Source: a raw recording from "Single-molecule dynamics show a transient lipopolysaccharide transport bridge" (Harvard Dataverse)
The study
The authors film single dye-labelled subunits (LptA-E) of the machine that carries LPS from the inner to the outer membrane, in bacteria inferred to be live Escherichia coli, and compare conditions such as extra LptC and LpxC inhibition, with controls.

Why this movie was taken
It is one of several tracking recordings of labelled LptC, the inner-membrane-anchored subunit, in cells carrying arabinose-inducible extra wild-type LptC. These were induced (dose unknown); others are uninduced controls. Yellow to white: labelled LptC, by TIRF (only the side next to the coverslip is lit). Blue: cell bodies, from one inverted phase-contrast still taken about 33 s earlier and repeated in every frame, so it cannot show change and may be offset. Single panel; 150 frames, 0.10 s apart, 0 to 15.2 s, the start of a 51 s recording; no stimulus recorded during it. The 30.7 µm square (0.080 µm per pixel) is a smoothed, background-subtracted, spot-rich crop with its own contrast, so brightness and spot counts cannot be compared between movies. Spots may bleach, blink or leave the lit zone; some may be dye on the glass.

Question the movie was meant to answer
How do labelled LptC molecules move when extra wild-type LptC is induced, compared with uninduced cells?

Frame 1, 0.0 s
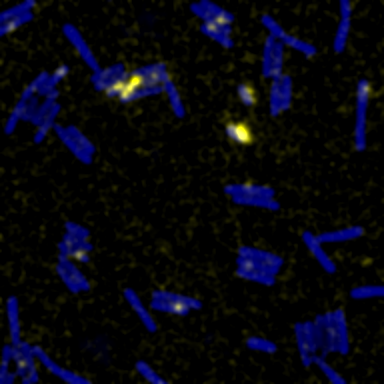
The system is the Lpt machine, which carries newly made LPS from the inner to the outer membrane of a Gram-negative cell. From other work, the ATPase LptB₂ drives LptF and LptG to extract LPS from the inner membrane. LPS then passes to the periplasmic domain of LptC, along LptA, and to LptDE, which inserts it into the outer surface. LptC has a single membrane helix, so a copy outside a bridge should diffuse in the inner membrane, while one bridged to LptDE should be held nearly still. Extra wild-type LptC, presumably unlabelled, could compete for LptB₂FG and leave more labelled copies mobile; that is the expectation being tested, not yet a result.

Most rods, single or in small side-by-side groups, carry no clear LptC signal in the lit membrane or only one or two faint spots, as sparse labelling would give. One grouped cell instead has bright LptC signal along much of its length, so many labelled molecules probably overlap there. Two short, isolated bodies are also bright; they may be damaged cells or debris that bound dye, and their signal sits to one side, perhaps because the earlier cell image is offset. A single frame cannot separate bridged from diffusing LptC.

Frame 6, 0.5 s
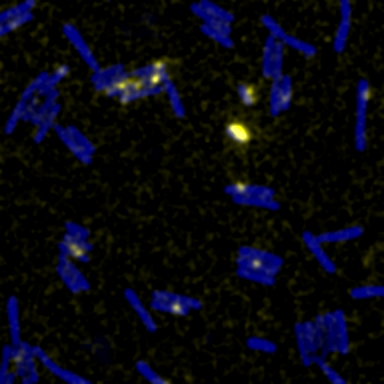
Labelled LptC already shows several kinds of behaviour, as a mix of free and slower copies would. In the bright grouped cell, the LptC pattern rearranges at each 0.1 s step, breaking from a continuous patch into separate spots while signal gathers toward one end. That speed suits diffusion in the inner membrane, although overlapping molecules cannot be followed individually and the dimming of the middle may include bleaching.

By contrast, one LptC spot in a small side-by-side group stays within about 0.3 µm of its start throughout. Another, at the edge of the horizontal group at centre, creeps about 0.6 µm along that edge, which fits slow diffusion rather than a fixed tether. The first could be held in a bridge to LptDE, but half a second is short and dye stuck to the glass would look similar. Two spots in another group fade away, through bleaching, blinking or leaving the lit membrane.

The signal on the brighter short body shifts and changes shape, so a fixed image offset cannot be the whole explanation; rocking or redistribution may contribute.

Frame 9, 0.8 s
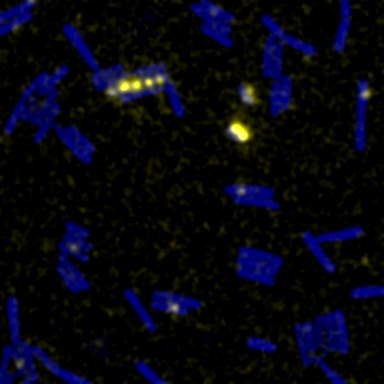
LptC in the LptC-rich cell redistributes piecemeal, as overlapping mobile copies would. At 0.6 s its spots are spread across the cell and onto the group's edges. One step later they lie in a row along its long axis, and the row persists at 0.8 s with small shifts and brighter spots. The two end spots of the row were already there at 0.6 s and move no more than about 0.2 µm, while spots between them brighten and the side spots go. A rocking cell should have carried the ends too, so separate movement of copies fits better. Bleaching cannot brighten spots, so some copies must have gathered, entered the lit membrane or recovered from a dark state.

Elsewhere, the slow LptC spot in its small group has shifted only about 0.2 µm, and a spot near one pole of a lone rod also stays put. Both fit LptC held in a bridge, though dye on the glass remains possible. In another group, a single spot dims and blurs before vanishing, perhaps as LptC diffused out of the lit membrane, although blinking or bleaching could also remove it.

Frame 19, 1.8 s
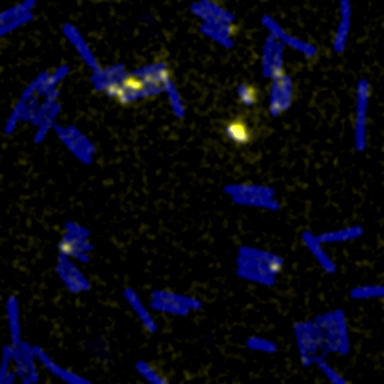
Labelled LptC shows a mixture of mobilities rather than one shared behaviour. In the LptC-rich cell, the row of spots lasts until 1.0 s, then comes apart piecemeal: the spots toward one end merge or dim while the brightest central patch stays near mid-row, and smaller spots come and go around it. A rocking body would have shifted the pattern together, so overlapping LptC copies moving separately remain the better reading.

Sparser cells are easier to read. A spot in one small group wanders within about 0.6 µm for the whole second, about what slow diffusion in the inner membrane would give, so it need not be bridged. In the four-sided group, LptC reappears at 1.1 to 1.2 s about 0.4 µm from where a spot had faded at 0.7 s, then drifts about 0.8 µm toward the group's edge by 1.8 s. That is probably one mobile copy whose dye recovered. The lone rod's polar LptC stays put until it fades, so bleaching or blinking is likelier than diffusion away.

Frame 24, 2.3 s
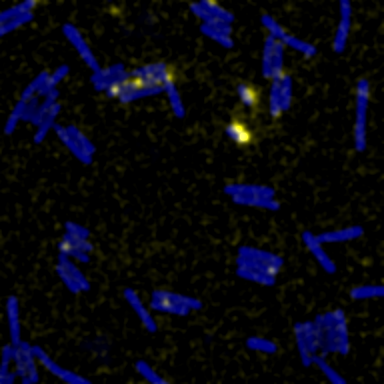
Several LptC copies now look slow, but none stays visible long enough to count as firmly bridged. In the lower small group, whose slow spot had faded at about 1.0 s and flickered back only briefly near 1.5 s, a spot emerges at 1.9 s, brightens and shifts only about 0.3 µm by 2.3 s. It lies within about 0.6 µm of the faded one, so the same slow copy recovering from a dark state is likely, though a second copy could do this. The LptC in the left-hand small group shifts, nearly fades by 2.1 s, then reappears close to its 1.8 s position. Blinking of a tethered copy would do that, though so would a brief excursion or a second molecule. By contrast, the spot on the edge of an upper group disappears by 2.1 s.

The LptC-rich cell keeps signal near both ends and mid-cell but abruptly loses its side patch between 2.1 and 2.2 s, leaving a row again. Movement out of the lit membrane or bleaching could explain the loss. A faint spot off any cell at 2.2 and 2.3 s shows that off-cell signal can also look still.

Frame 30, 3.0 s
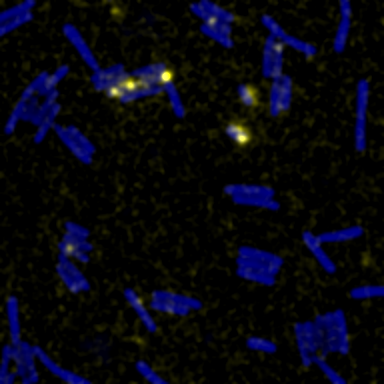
LptC still shows a range of mobilities, with slow copies now the easiest to follow. In the left-hand small group, LptC stays visible throughout, dimming midway, while wandering about 0.5 µm. That favours slow movement in the membrane over rigid tethering. LptC in the lower small group drifts farther, about 0.6 µm by 2.8 s, before fading at 3.0 s, so it is mobile and not bridged. By contrast, the spot in the group to its right holds its position at 2.4 s and is gone by 2.6 s, so bleaching or blinking is likelier than escape by slow diffusion.

In the LptC-rich cell, signal at one end brightens sharply by 2.6 s and then holds still, while mid-cell spots shift and a side spot comes and goes. This spot outshines those in sparse cells, so it may contain several held copies, though polar geometry or stuck dye could also contribute. Stillness alone cannot prove bridging: faint off-cell spots also recur in place.

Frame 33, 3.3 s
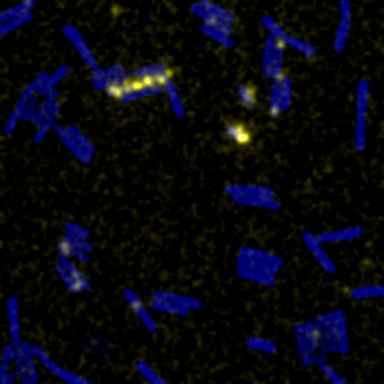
Several LptC copies in the LptC-rich cell are more mobile than I thought. The bright polar spot stretches at 3.1 s and resolves into two at 3.2 s, and by 3.3 s the tip is dim while separate spots line the cell's long axis. Dispersal in 0.3 s suits membrane diffusion of overlapping copies, so my earlier suggestion of held copies or stuck dye at this pole is weakened. Bleaching could dim the tip but not fill in the row; a small rocking of the cell still could contribute.

Sparse cells show slower LptC. One copy near the upper end of the right-hand pair of groups shifts only about 0.3 µm, as a slowed or bridged copy might. The spot at the far end of that pair, seen there on and off since 1.7 s, moves about 0.3 µm between 3.1 and 3.2 s and less at 3.3 s. That looks like one or more slow copies wandering near the cell end, and the pause is too short to read as capture. In the left-hand group, LptC drifts another 0.4 µm toward the cell edge, again favouring slow movement over rigid tethering.

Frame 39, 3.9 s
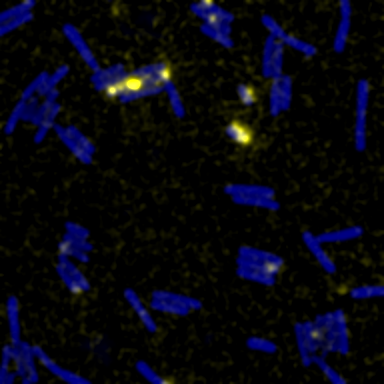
Slow LptC becomes easier to recognise in several sparse cells, as expected if some copies are held in, or briefly join, a larger complex. In the upper group, one LptC spot brightens but shifts no more than about 0.3 µm through 3.9 s. The copy at the left-hand group's edge, which had been drifting, now stays put although it dims midway. In the four-sided group right of centre, a spot emerges at 3.6 s and barely moves, but 0.3 s is too short to call it bridged. By contrast, LptC in a lone rod probably drifts just under 1 µm along the cell before nearly fading.

Both spots in the right-hand pair fade by 3.7 s, so the possible capture there cannot be tested.

In the LptC-rich cell, signal at one end holds its position from 3.5 to 3.8 s, then dims as the mid-cell patch enlarges and the opposite tip brightens. Overlapping copies gathering briefly could explain this; held copies, bleaching or dye recovery may contribute.

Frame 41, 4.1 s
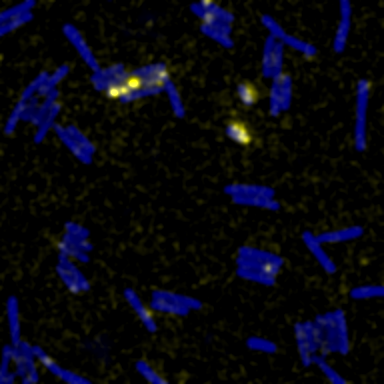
Several sparse LptC copies stay slow, as copies held in or dragged by a larger Lpt complex would. LptC in the four-sided group, seen since 3.6 s, shifts only about 0.2 µm through 4.1 s. That makes slowing more convincing, but half a second still cannot prove bridging. In the upper group, LptC drifts about 0.3 µm and dims. The lone rod's faint LptC brightens again at 4.0 s and then shifts about 0.4 µm, so its earlier fading was probably not bleaching, unless a second copy appeared.

In the lower cells of the right-hand pair, a faint spot marks the lower end at 4.0 s and another appears toward their upper end at 4.1 s. Nearly 3 µm in 0.1 s is implausibly fast for a membrane protein, so these are probably different copies.

In the LptC-rich cell, the mid-cell patch contracts but keeps its position, signal at one end flickers up at 4.0 s without lasting gain, and the opposite tip dims. This fits dispersal of overlapping mobile copies beside slower ones, though bleaching or a dark state could also dim the tip.

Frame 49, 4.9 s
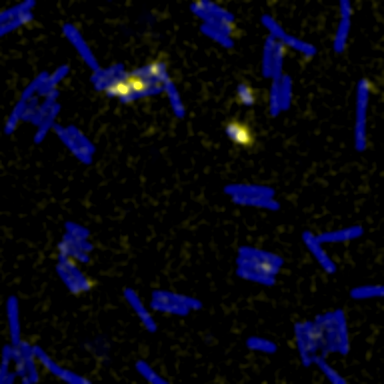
One sparse LptC copy now behaves as a bridged copy should. At the lower tip of the left-hand group it appears at 4.2 s and stays within about 0.2 to 0.3 µm through 4.9 s, no more than a fixed spot's position error would give. Binding to LptDE, confinement by the pole or stuck dye could all hold it. LptC in the four-sided group is looser, wandering about 0.5 µm, brightening at 4.6 s and blurring by 4.9 s, so a slow rather than fixed copy has probably persisted there for 1.3 s. The lone rod's LptC, which earlier seemed to drift, barely moves until 4.8 s and is gone at 4.9 s. This could be a mobile copy that was captured and then bleached or blinked, although a second molecule is possible. In the upper group, LptC appears at one edge at 4.4 s, holds there, and fades by 4.9 s.

In the LptC-rich cell, the mid-cell patch persists while signal at one tip brightens, splits and dims. Between 4.6 and 4.8 s, signal at the other end shifts inward by about 0.6 µm. Mobile copies beside slower ones would do this, but overlapping molecules could exchange identities.

The smaller short body dims, probably by bleaching.

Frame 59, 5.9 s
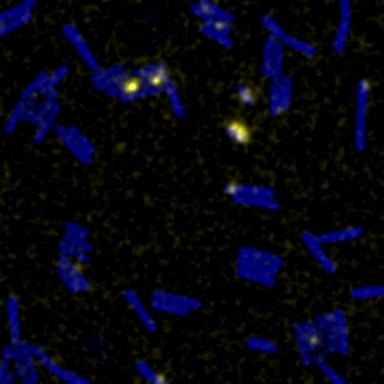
Slow LptC copies now show more than one behaviour, as expected if some are firmly held and others only slowed. The copy at the lower tip of the left-hand group keeps its place within about 0.2 µm until 5.6 s, and LptC at the tip of the long lone rod also stays put, but a pole itself could restrict movement. In the large group at lower right, LptC, on view since about 4.5 s, stays within about 0.4 µm, so it is slow and could be bridged. In the four-sided group, by contrast, LptC drifts about 0.9 µm toward the cell edge before fading by 5.7 s, so slow diffusion fits there and a fixed bridge does not.

In the uppermost group, LptC moves about 0.7 µm from the edge between 5.2 and 5.4 s through an intermediate position, then slows. A mobile copy probably entered a slower spell or was captured; the connected steps make a second molecule less likely.

The LptC-rich cell dims sharply at 5.2 s, but its mid-cell signal recovers by 5.4 s. Bleaching alone cannot explain that; blinking or movement through the lit membrane probably contributes.

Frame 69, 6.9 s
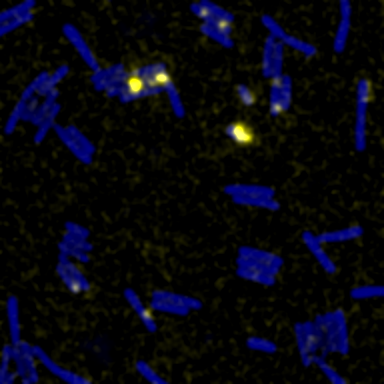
Some LptC copies keep their place for long enough to strengthen the case for a slow or held population, as bridging to LptDE would produce. In the large lower-right group, LptC stays within about 0.3 µm until 6.7 s and has nearly vanished at 6.9 s. A sudden loss without drift suggests one dye bleaching or blinking rather than LptC escaping, though stuck dye still fits. In the lone rod near the lower centre, LptC appears at 6.2 s and holds about equally well to 6.9 s.

Separate copies explain what might pass for fast movement. In the left-hand group, spots near mid-cell and at the cell end are lit together at 6.0 and 6.2 s, so signal moving to the end need not be one copy travelling about 1.5 µm. In the long lone rod, a second spot joins the polar one from about 6.2 s and is clear at 6.6 s, about 1 µm along the cell. The polar copy itself has not left, so its retention at the pole still stands.

In the LptC-rich cell, the mid-cell patch breaks up at 6.4 s and re-forms by 6.9 s while the tip brightens, favouring regrouping mobile copies over a stable cluster.

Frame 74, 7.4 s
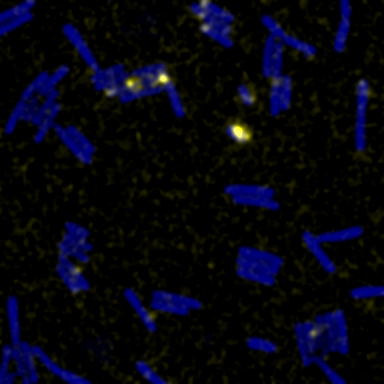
LptC in the LptC-rich cell disperses while its tip signal persists, as mobile copies beside slower ones would. The mid-cell patch thins at 7.0 s, leaves a faint haze at 7.1 s, then condenses by 7.4 s into a much dimmer spot. That repeats the earlier regrouping, but the lower final signal suggests that some dyes bleached, went dark or left the lit membrane. The tip holds its position throughout, which held copies or polar geometry could explain.

In the lower right group, LptC returns by 7.0 s near where it had faded and then shifts only about 0.3 µm. My earlier suggestion of bleaching is therefore weakened; blinking, or a brief excursion, fits better unless a second copy appeared. The lone rod's LptC near the lower centre creeps about 0.4 µm while its brightness fluctuates, making about 0.6 µm since 6.2 s, so slow diffusion now fits it better than a fixed tether.

In the left-hand group, signal switches about 1.4 µm from the cell end at 7.0 s. Because faint signal shows at both places at 7.4 s, two copies are likelier than one jump.

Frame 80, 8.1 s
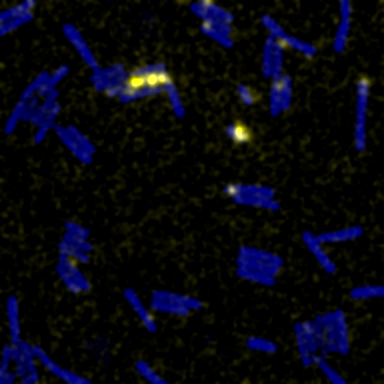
LptC signal in the LptC-rich cell recovers and redistributes, so overlapping copies are still exchanging along its membrane. The mid-cell spot spreads at 7.5 s, then signal builds piecemeal, and by 8.1 s three bright spots line the long axis. Bleaching cannot produce this gain, so the earlier dimming was not all bleaching; dark dyes recovering or copies re-entering the lit membrane fit better. The tip signal holds until 7.9 s, then spreads inward by about 0.7 µm, which weakens the case for firm retention there.

In the left-hand group, LptC drifts about 0.9 µm by 7.7 s, then stays within about 0.3 µm, as a slowed or captured copy might. The lower-right group's LptC holds its place at 7.5 s, then dims, and its faint remnant shifts about 0.4 µm by 7.8 s before it is lost. It was therefore slow rather than fixed, and may have left the lit membrane, although blinking or bleaching could also end it.

In the right-hand pair, one newly visible copy barely moves from about 7.8 s and another drifts about 0.4 µm, but both tracks are too short to diagnose bridging.

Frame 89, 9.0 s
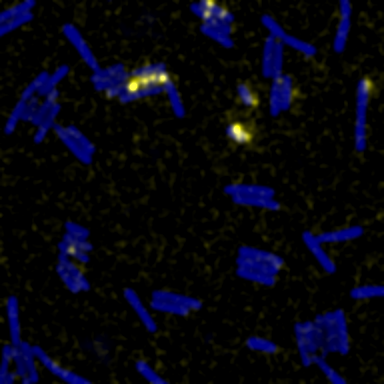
Held-looking LptC copies seldom outlast their dye's visible time, so capture in a bridge stays hard to separate from slow diffusion. In the left-hand group, LptC keeps to within about 0.5 µm until 8.4 s, then nearly vanishes; signal at 9.0 s lies about 1 µm away from its 8.1 s position. The possible capture there was therefore brief, or this is a second copy. In the lower cells of the right-hand pair, LptC moves about 0.4 µm one way by 8.4 s, then about 0.8 µm back, as a slow copy wandering without a fixed tether would. Beside it, a spot on those cells' outer edge appears at about 8.5 s and then stays within about 0.1 µm, which fits either a bridged copy or dye on the glass. The lone rod's LptC near the lower centre brightens in place at 8.2 s and is gone by 8.4 s, favouring bleaching or blinking.

In the LptC-rich cell, spots merge, a side spot appears by 8.7 s, and by 9.0 s the main patch has broken into a chain, again fitting mobile overlapping copies.

The smaller short body's signal recovers at one end, so its earlier dimming was not all bleaching.

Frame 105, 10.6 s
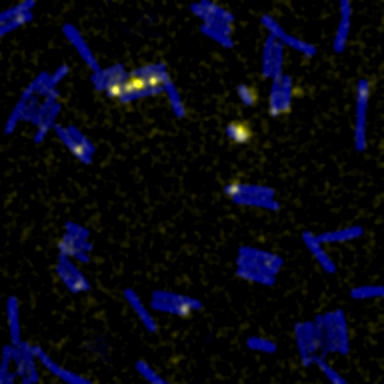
Some LptC copies look held for a second or so, while slow diffusion and several copies taking turns explain most apparent releases. In the left-hand group, two spots are visible together from 9.1 s, so two copies best explain the earlier apparent 1 µm shift. The lower one stays within about 0.4 µm until 10.1 s, and by 10.3 s signal lies about 1 µm away, near the cell end. A spot was already lit there at 9.7 to 9.9 s beside the first, so a third copy is likelier than release. LptC in the top-left group creeps about 0.6 µm from 9.5 to 10.6 s, as a slow mobile copy would. The spot on the outer edge of the right-hand pair is different: it stays within about 0.2 µm throughout, and is either firmly held or dye on the glass.

In the horizontal group at centre, LptC appears near one cell end, goes dark at 9.8 s and returns within about 0.4 µm, then creeps toward the tip. A slow copy blinking near the pole fits this better than stuck dye.

In the LptC-rich cell, a mid-cell patch persists while neighbouring spots regroup and signal extends about 1 µm outward, possibly into an adjoining cell. Slower and mobile copies therefore still coexist there.

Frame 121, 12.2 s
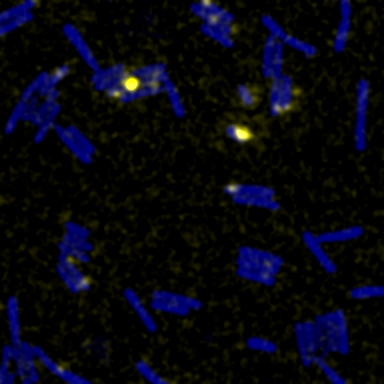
The LptC-rich cell shows copies dispersing and then appearing to collect in one compact place, as mobile copies meeting a slow or held cluster might. Its mid-cell patch elongates at 11.1 s and breaks into several spots by 11.4 s. By 11.5 s one much brighter spot has formed near mid-cell, and its centre shifts less than about 0.2 µm through 12.2 s as its neighbours fade. Mobile copies converging, dark dyes recovering or chance overlap could all explain this, and brightness cannot count molecules here.

In sparse cells, LptC in the uppermost group fades at 11.3 s and reappears by 11.6 s, wandering over about 0.6 µm in all, so it is slow rather than fixed. In the horizontal central group, LptC creeps about 0.5 µm to the tip by 10.9 s, fades by 11.7 s and returns there, as a slow, blinking copy near the pole would.

In the right-hand pair, signal seems to shift over 1 µm from the lower end and back, but both places are lit at 12.1 s, so two copies taking turns are likelier. The spot on its outer edge stays in place throughout, as a bridged copy or stuck dye would.

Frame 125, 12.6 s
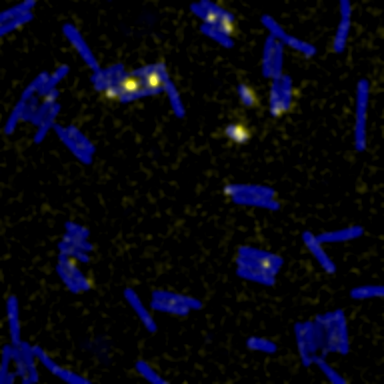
The compact LptC signal in the LptC-rich cell behaves increasingly like a slow or held cluster. It keeps its place within about 0.3 µm to 12.6 s, about a second after it formed, while its brightness fluctuates. A second spot about 1.8 µm away, dim in place since 12.3 s, brightens sharply within one 0.1 s step at 12.6 s. Dark dyes recovering or mobile copies overlapping there could do this; growth of a new complex is unlikely so quickly.

In sparse cells, LptC in the uppermost group nearly vanishes at 12.4 s and returns almost in place beside a brightening copy at the edge, as a held copy blinking would. LptC in the four-sided group brightens at 12.5 s at a place where a faint spot has flickered within about 0.1 µm since 10.4 s, so it is among the stillest copies here and a good candidate for bridging, though stuck dye fits too. In the horizontal central group, the cell-end LptC creeps about 0.4 µm toward the tip as it dims, so stuck dye looks less likely there than slow or pole-restricted LptC.

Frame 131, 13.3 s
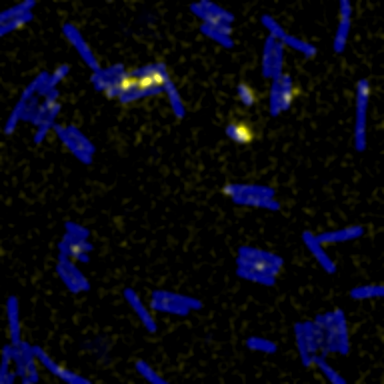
The compact LptC signal in the LptC-rich cell does not last, so overlap of mobile copies now explains it better than a stable cluster. It stretches along the cell axis from 12.8 to 13.0 s, then contracts at 13.1 s as signal builds toward the opposite end. By 13.3 s three spots line the axis, and the second condensed spot has also changed shape within a few frames. My reading of an increasingly held cluster was too strong, although slower copies could remain within the mix.

Sparse copies look slower. The still LptC in the four-sided group goes dark by 12.9 s, and a spot returns at 13.1 s about 0.4 µm away, farther than the first had strayed, so a second copy is likelier than the same one blinking. The horizontal central group's cell-end LptC dims at 13.0 s and recovers in place, again fitting a slow, blinking copy. In the right-hand pair, signal leaves the lower end after 12.9 s and is bright about 1 µm away by 13.1 s. Both places are faintly lit between, at 13.0 s, so a different copy is likelier than fast diffusion. The spot on that pair's outer edge stays put.

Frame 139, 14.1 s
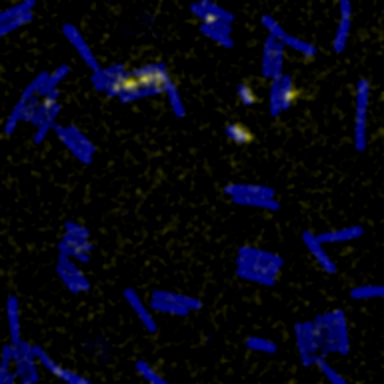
Some sparse LptC copies keep their place, going dark and coming back, as held or slowed molecules with blinking dyes would, while others wander. In the left-hand group, LptC vanishes at 13.4 s and is back by 13.8 s within about 0.2 µm, so a dark state fits better than escape. In the uppermost group, LptC brightens at 13.6 s and then stays within about 0.3 µm to 14.1 s. LptC in the four-sided group wanders over about 0.6 µm, as slow diffusion would carry it, then fades. The lone right-hand rod's polar copy and the horizontal group's cell-end copy disappear without drifting, so bleaching or blinking is likelier than release.

At the right-hand pair, two spots about 0.9 µm apart coexist at 13.3 and 13.4 s, making separate copies likelier than one fast jump. The one on the outer edge has not moved for several seconds, while its neighbour wanders.

In the LptC-rich cell, signal gathers toward one end by 13.6 s, spreads into a chain by 13.8 s, then dims by 14.1 s. Mobile overlapping copies fit the redistribution; because the uppermost group's copy stays bright, the dimming is probably local bleaching, blinking or exit from the lit zone.

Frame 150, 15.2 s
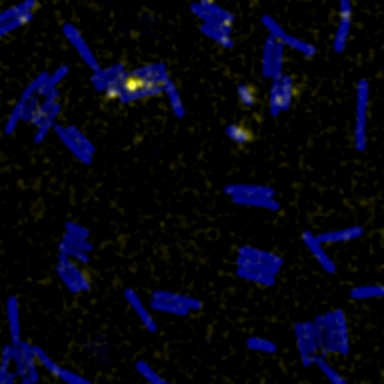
The LptC-rich cell again switches from a chain to compact spots, while sparse cells show LptC that drifts or keeps its place. By 14.5 s the chain has collapsed to one bright spot, and this stays within about 0.3 µm to 15.2 s. A second spot near the far end holds from about 14.7 to 15.1 s and is gone at 15.2 s. Slow or held copies could anchor such spots, but earlier ones dispersed, so overlap or dye recovery remains possible.

In the large group at far left, LptC creeps about 0.9 µm along a cell toward its end by 15.1 s as it blurs, which fits slow diffusion if it is one copy. In the left-hand group, the copy that had blinked in place is gone, and signal shows instead at the far cell end. LptC in the right-hand pair probably moves about 0.8 µm inward, with dim intervals, while the spot on the outer edge remains fixed beside it. In the top-left group, LptC stays within about 0.4 µm from 14.5 s, which is too short to tell slow movement from bridging.

This induced recording therefore shows mixed mobility, but without the uninduced controls it cannot show whether extra LptC released labelled copies.

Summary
From other work, LptC receives LPS that LptB₂FG extracts from the inner membrane and passes it to LptA and on to LptDE in the outer membrane. LptC should diffuse when free and be nearly still when bridged; another inner-membrane protein, TolA, slows to outer-membrane-protein speed when bridged (PMC5852019).

Over 15.2 s, labelled LptC showed mixed mobility. Most copies that could be followed in sparse cells moved about 0.3 µm in 0.3 s, roughly 0.08 µm²/s, so they were slow but mobile. A few were as still as fixed dye, as at the lower tip of the left-hand group (4.2 to 5.6 s) and in the four-sided group (10.4 to 12.5 s). Others crept: LptC in the lone rod near the lower centre moved about 0.6 µm between 6.2 and 7.4 s, and LptC in the far-left group about 0.9 µm after 14.1 s. Several apparent jumps were separate copies lit together.

One LptC-rich cell kept rearranging, often within tenths of a second, although its signal stayed strongest near mid-cell. It formed separate spots at 3.0 s, a row by 10.6 s and a compact spot at 15.2 s, with losses and recoveries between. Overlapping mobile copies explain this best, though slower ones may be among them. Blinking, bleaching and exit from the lit membrane limited most tracks.

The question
This movie answers the question partly. With extra LptC induced, labelled LptC is neither all fast nor all still. Slow, drifting copies predominate, as in the four-sided group (5.0 to 5.6 s), the left-hand group (7.4 to 7.7 s) and the top-left group (9.5 to 10.6 s). LptC in the lower-right group is slower (4.5 to 7.8 s) but still drifts. Copies at the long lone rod's pole (4.1 to 6.2 s) and the left-hand group's tip look held. Regrouping in the LptC-rich cell (3.1 to 3.3 s, 12.8 to 13.3 s) also suggests movement, but identities are lost there.

Confinement does not prove bridging, because poles, other complexes or stuck dye could cause it, and copies fast enough to blur within 0.1 s are missed. The comparison with uninduced cells stays open: in one uninduced recording about as few tracks were nearly still (7% of 30, against 8% of 50 here). That is too few to detect or exclude an effect.

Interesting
1. One cell carries far more LptC signal than its neighbours throughout. It may make more labelled protein, or a leaky envelope may admit dye. The difference is clear, its cause unknown. A dead-cell stain, an unlabelled-strain control and single-cell LptC measurement would separate these.

2. Compact signal in that cell recurs near mid-cell (3.0, 5.9, 10.6, 15.2 s), where the time-averaged signal is about twice that along the rest of the cell, despite dispersing between. LptC may repeatedly pause there, perhaps where Lpt complexes or division proteins gather; the earlier cell image has a gap or constriction nearby. Confidence is low, since cell geometry and chance overlap could do this. Sparser labelling, occupancy maps and co-imaging LptD and FtsZ would test it.

3. A spot on the outer edge of the right-hand pair appears at about 8.5 s and stays in place to the end, over 6 s, while neighbouring LptC wanders. It could be a bridged copy, but off-cell spots are just as still, so confidence that it is LptC is low. Filming unlabelled cells with the same dye, and outlining cells during the movie, would test it.

